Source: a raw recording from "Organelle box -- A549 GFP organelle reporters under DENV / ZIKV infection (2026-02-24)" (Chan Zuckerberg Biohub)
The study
Live A549 human lung adenocarcinoma cells, each well carrying one GFP-tagged organelle marker, were imaged in 3D every 6 hours on a spinning-disk confocal in two uninfected wells, a Dengue-virus well and a Zika-virus well. The collection allows organelles to be compared with and without infection.

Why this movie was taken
It is one field of an uninfected control, well A4, among 17 uninfected fields (wells A4, B4), 9 Dengue and 9 Zika fields with this marker. It was not chosen for what it shows. Left panel: GFP-tagged ATG101, a marker for autophagosome formation sites, as a maximum projection that may not span the cells' whole depth, reduced in size, gamma 0.7, fixed contrast; the brightest parts can saturate. Right panel: label-free phase of the same field, one plane, reconstructed from brightfield. Scale 0.352 µm per pixel. Only 4 frames, at 0, 6, 12 and 18 h after the first frame, so cells can move, divide or detach unseen in between. No virus was added here. There is no correction for bleaching, drift or focus, and no nuclear or membrane channel is shown. Fields of one well may overlap and are not independent replicates.

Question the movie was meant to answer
In uninfected cells, how is the ATG101 signal distributed, and do it, the cells' shape or their number change over 18 h, as a baseline for the infected wells?

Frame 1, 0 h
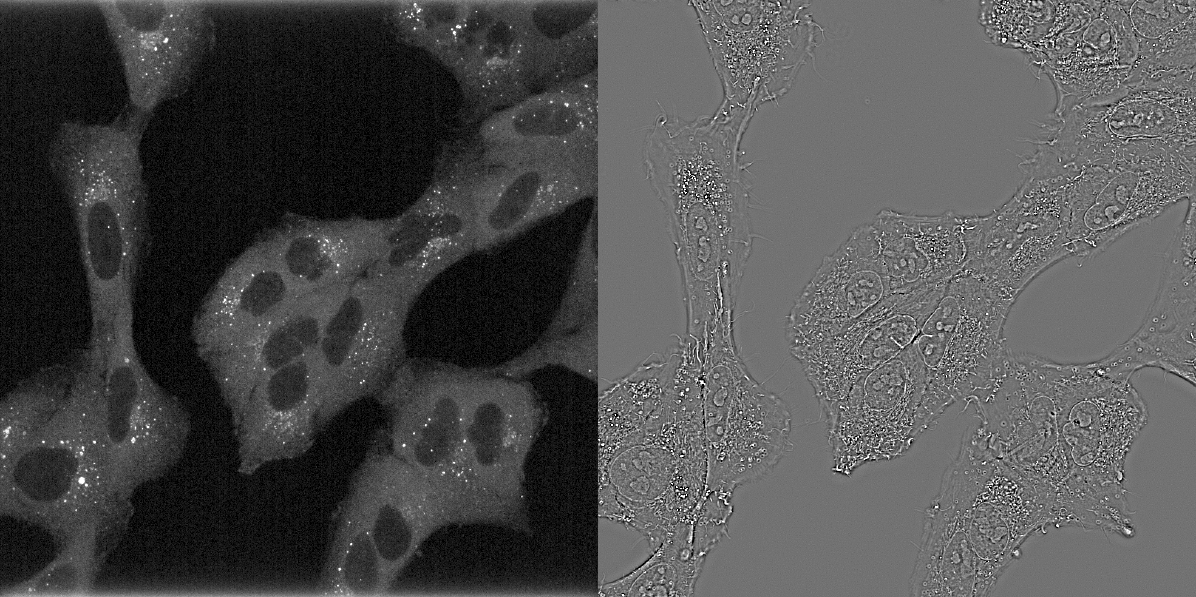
These are A549 lung adenocarcinoma cells, growing as flat, epithelial-like islands joined by stretched cells, with bare substrate between them. ATG101 is known from other work to bind ATG13 within the ULK1 complex (ULK1, ATG13, FIP200, ATG101), which starts autophagosome formation. In fed cells mTORC1 restrains this complex, leaving most of it free in the cytosol. Starvation or stress releases it to gather at ER-associated sites, where it helps recruit ATG9 and the lipid kinase that makes PI3P, then leaves within minutes (its partner ATG13 stays about 3 min; PMC7138195). Dengue and Zika remodel the ER and engage autophagy, so this virus-free well shows how much ATG101 distribution, cell shape and number vary without infection.

At 0 h most ATG101 appears as a diffuse cytoplasmic pool, largely excluded from the nuclei, which stand out as dark shapes: mostly ovals, but a few already lobed, as in the cell bridging from the central island and one in the upper-right group. Every well-seen cell also carries puncta, often crowded on one side of the nucleus, consistent with basal initiation. Some clusters, however, lie where phase shows dense granules, so some spots could be ATG101 on, or autofluorescence from, lysosome-related bodies; one image cannot tell these apart or measure flux. The cells look healthy: well spread, with clear nucleoli and fine edge fibres, and none is obviously rounded for mitosis or dying.

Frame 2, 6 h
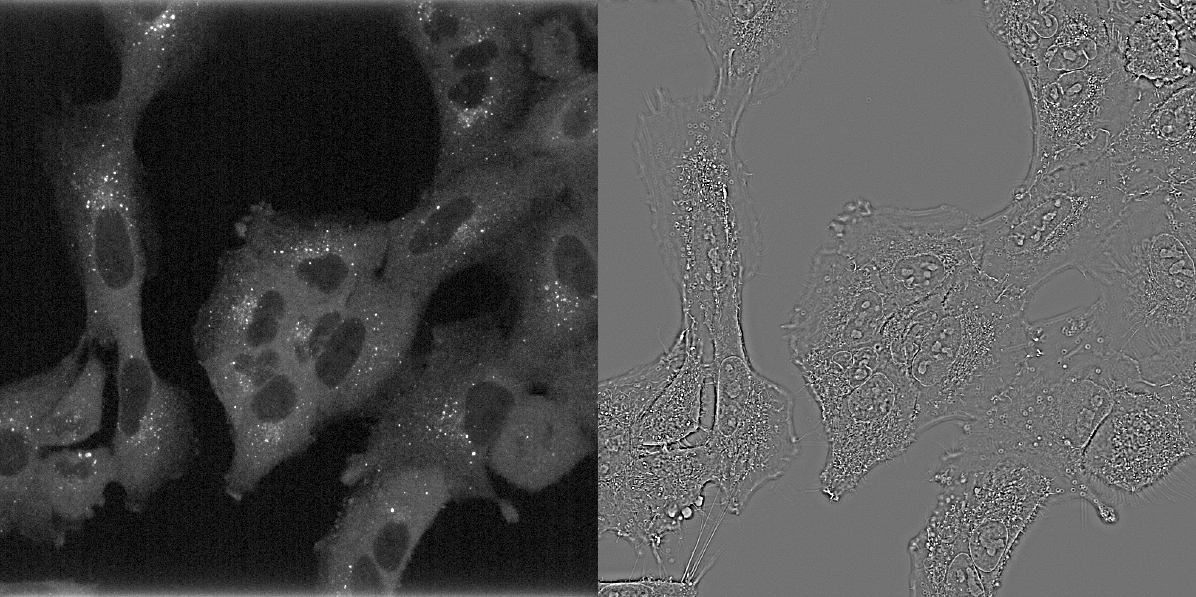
The cells migrate, reshape and begin to divide while ATG101 keeps its diffuse pool and perinuclear puncta. On the right, broad thin cytoplasm fills most of the gap beside the central island; at lower left a cleft has opened and straight retraction fibres mark an edge that pulled back.

One cell inside the central island has probably divided. Its single large nucleus has been replaced by two smaller, lobed ones about 25 µm apart, each with its own puncta, while the four neighbouring nuclei hold their places. Phase shows rims around the lobes, so they look like re-formed nuclei.

At upper right a phase-dense cell has rounded to about 20 µm, with diffuse ATG101, almost no puncta and no clear dark nucleus. It is probably in mitosis, when envelope breakdown lets cytosolic protein mix and, in other cells, initiation is repressed (PMC7138195). A compact lower-right cell also has even ATG101 and few puncta, but is still some 33 µm wide, so it may be entering mitosis or simply be thick over its nucleus.

Puncta are roughly a fifth sparser per cell area than at 0 h, and diffuse ATG101 is slightly dimmer. That could mean less initiation, but thinning, bleaching or focus would also do it. Because initiation sites last minutes, persistent clusters mean repeated initiation or longer-lived granules.

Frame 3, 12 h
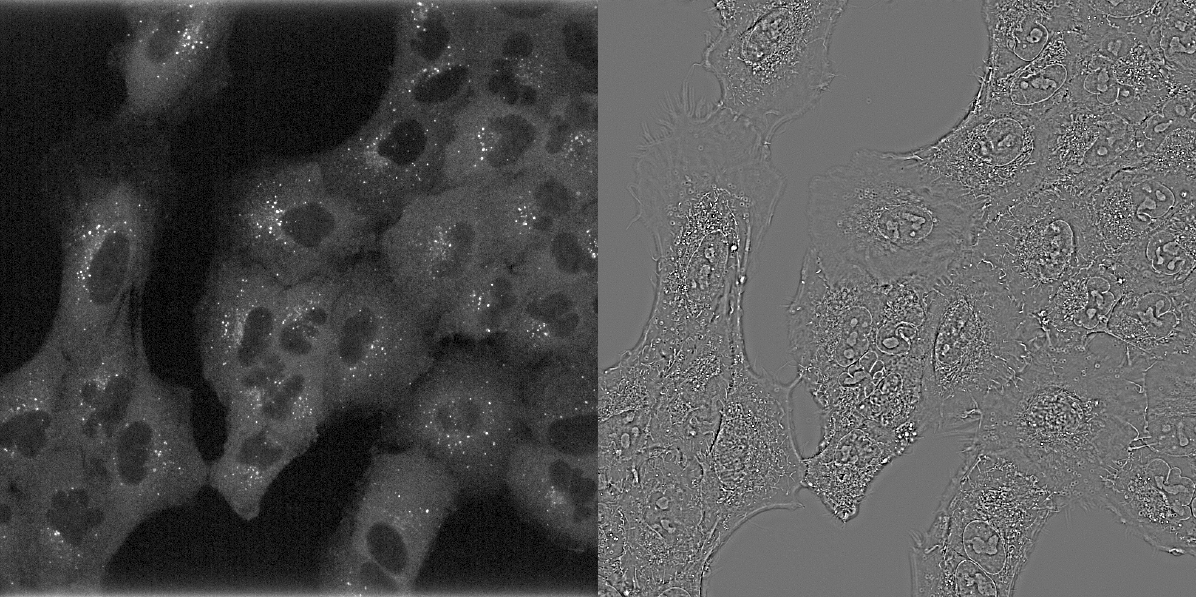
The cells have closed up into a more continuous sheet, while ATG101 keeps its baseline pattern. Spread cytoplasm now fills most of the hole between the central island and its right-hand neighbours, the lower-left cleft has sealed, and the island's lower tip meets the left-hand group. At upper left, the stretched cell extends a broad, fibre-edged lamella toward its neighbour; its dim ATG101 fits thin cytoplasm.

More nuclei are visible, especially on the right, and many are now lobed: in the island, in two cells at lower left and in several on the right. Phase shows rims and nucleoli in the clearer ones. Recent divisions could leave such nuclei, but at 6 h intervals division and inward migration cannot be separated.

Neither the rounded upper-right cell nor the compact lower-right one remains. Lobed nuclei now lie near both places, which fits division and respreading, but no daughter pair can be traced. A nearby spread cell has a faint nucleus ringed by puncta, showing that a nucleus can look pale without a rounded cell.

Most other cells still hold puncta beside one face of the nucleus, at about the same density as at 6 h. This suggests a maintained perinuclear organisation, with no sign of a culture-wide surge in autophagy initiation as the cells crowd.

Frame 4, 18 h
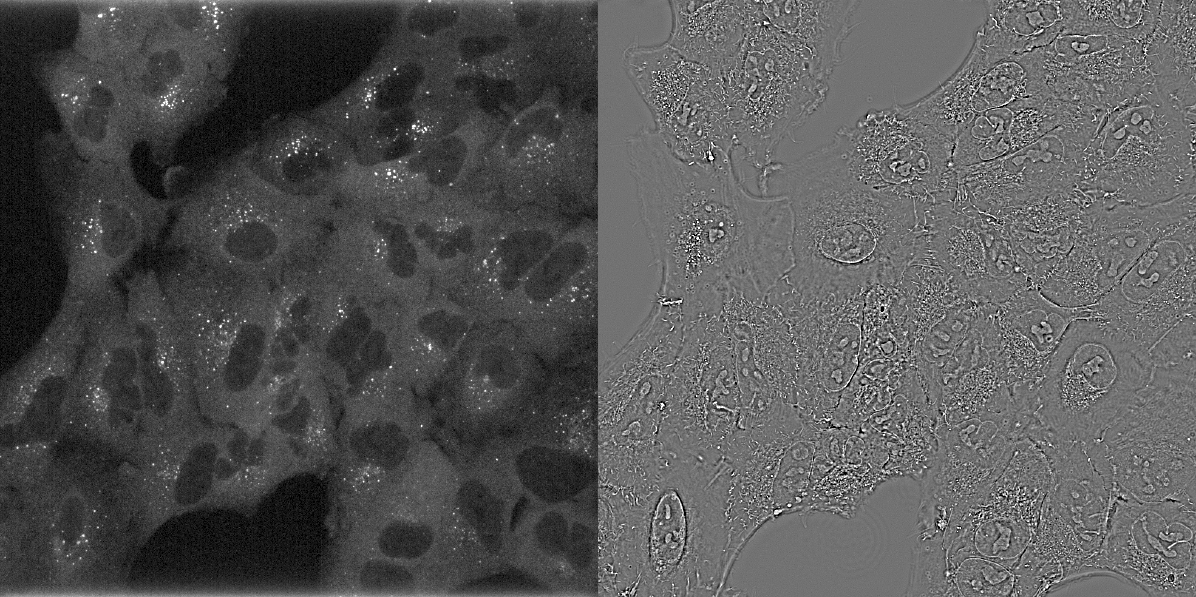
The cells have now joined into a nearly continuous sheet. Spreading lamellae from the left-hand group and the central island have met across the long channel, leaving a small pocket beside a curled edge and open substrate mainly at the margins. The dim ATG101 along this junction fits thin cytoplasm. More nuclei are in view, including two cells at upper left where one was clear before. Growth probably contributes, but no mitosis is caught and migration could also add cells.

ATG101 keeps its diffuse pool, dark nuclei and perinuclear puncta. In the central cell that seems to be the same one, puncta have shifted from the nucleus's left to its upper side, suggesting that the cluster or nucleus turned as the cell spread. A neighbour retains several small dark lobes, perhaps a multilobed or fragmented nucleus.

Over 18 h, then, cell arrangement and crowding change far more than ATG101 distribution. This baseline shows no obvious wave of initiation, but cannot exclude brief bursts or altered flux, so infected cells should be compared at similar crowding.

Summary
These uninfected A549 cells migrate, spread, probably divide and close into a sheet while ATG101 keeps much the same arrangement. From other work, ATG101 supports the ULK1 complex, which is largely cytosolic in fed cells and gathers briefly at ER-associated sites to start autophagosomes. At 0 h the cells form separate islands with diffuse cytoplasmic ATG101, dark nuclei and puncta, often crowded beside one side of the nucleus. By 6 h lamellae fill much of the right-hand gap, a cleft has opened at lower left, and one nucleus in the central island has been replaced by two smaller lobed ones, probably daughters. A rounded upper-right cell, almost without puncta, is probably in mitosis; a broader compact cell at lower right is less certain. At 12 h the cleft has closed, the islands touch, both compact cells are gone and lobed nuclei are common. By 18 h lamellae have bridged the long channel into a nearly continuous sheet. Puncta persist throughout, probably through repeated initiation, though longer-lived granules or autofluorescence remain possible.

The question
Partly answered. All four frames show diffuse, mostly nucleus-excluding ATG101 plus perinuclear puncta, with no culture-wide redistribution. The amount is not quite flat: detected puncta fall from about 15 to 12 per 1000 µm² of cell area by 6 h, then stay near 11–13, and diffuse signal is roughly 15–20% lower in all later frames than at 0 h. Three other uninfected fields, in both wells, show a similar early fall in puncta, so it belongs to the baseline; thinning, bleaching, focus or reduced initiation could cause it. Cell shape changes clearly: cell-covered area grows from about half the field to nearly nine-tenths. Visible nuclei roughly double, from about twenty to the high thirties, although lobed nuclei make counting approximate and division cannot be fully separated from migration. One field sampled every 6 h cannot measure puncta lifetimes or flux, so infected wells should be compared at matched time and crowding.

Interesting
1. Multilobed or clustered dark profiles are present in a few cells at 0 h and become common by 12 h, in the central island, at lower left and on the right; other uninfected fields show them too. Phase shows rims and nucleoli in the clearer ones, so lobed nuclei or micronuclei are likelier than vacuoles. Some follow a probable division, but the cause is unknown; a DNA and lamin stain with minute-scale imaging would test faulty division.

2. The stretched left-hand cell keeps puncta on the nuclear side facing its broad upper lamella from 0 to 12 h; a cell in that area has them to the nucleus's left at 18 h. The cluster may follow the centrosome and Golgi as the cell repolarises. Confidence is low to moderate; co-label these structures and depolymerise microtubules.

3. Puncta overlap granular regions in phase in many cells. Some may be lysosome-related bodies rather than initiation sites. Confidence is moderate for the overlap and low for the identity; image untagged cells, co-label FIP200, WIPI2 and LAMP1, and track puncta every few seconds with and without ULK1 inhibition.

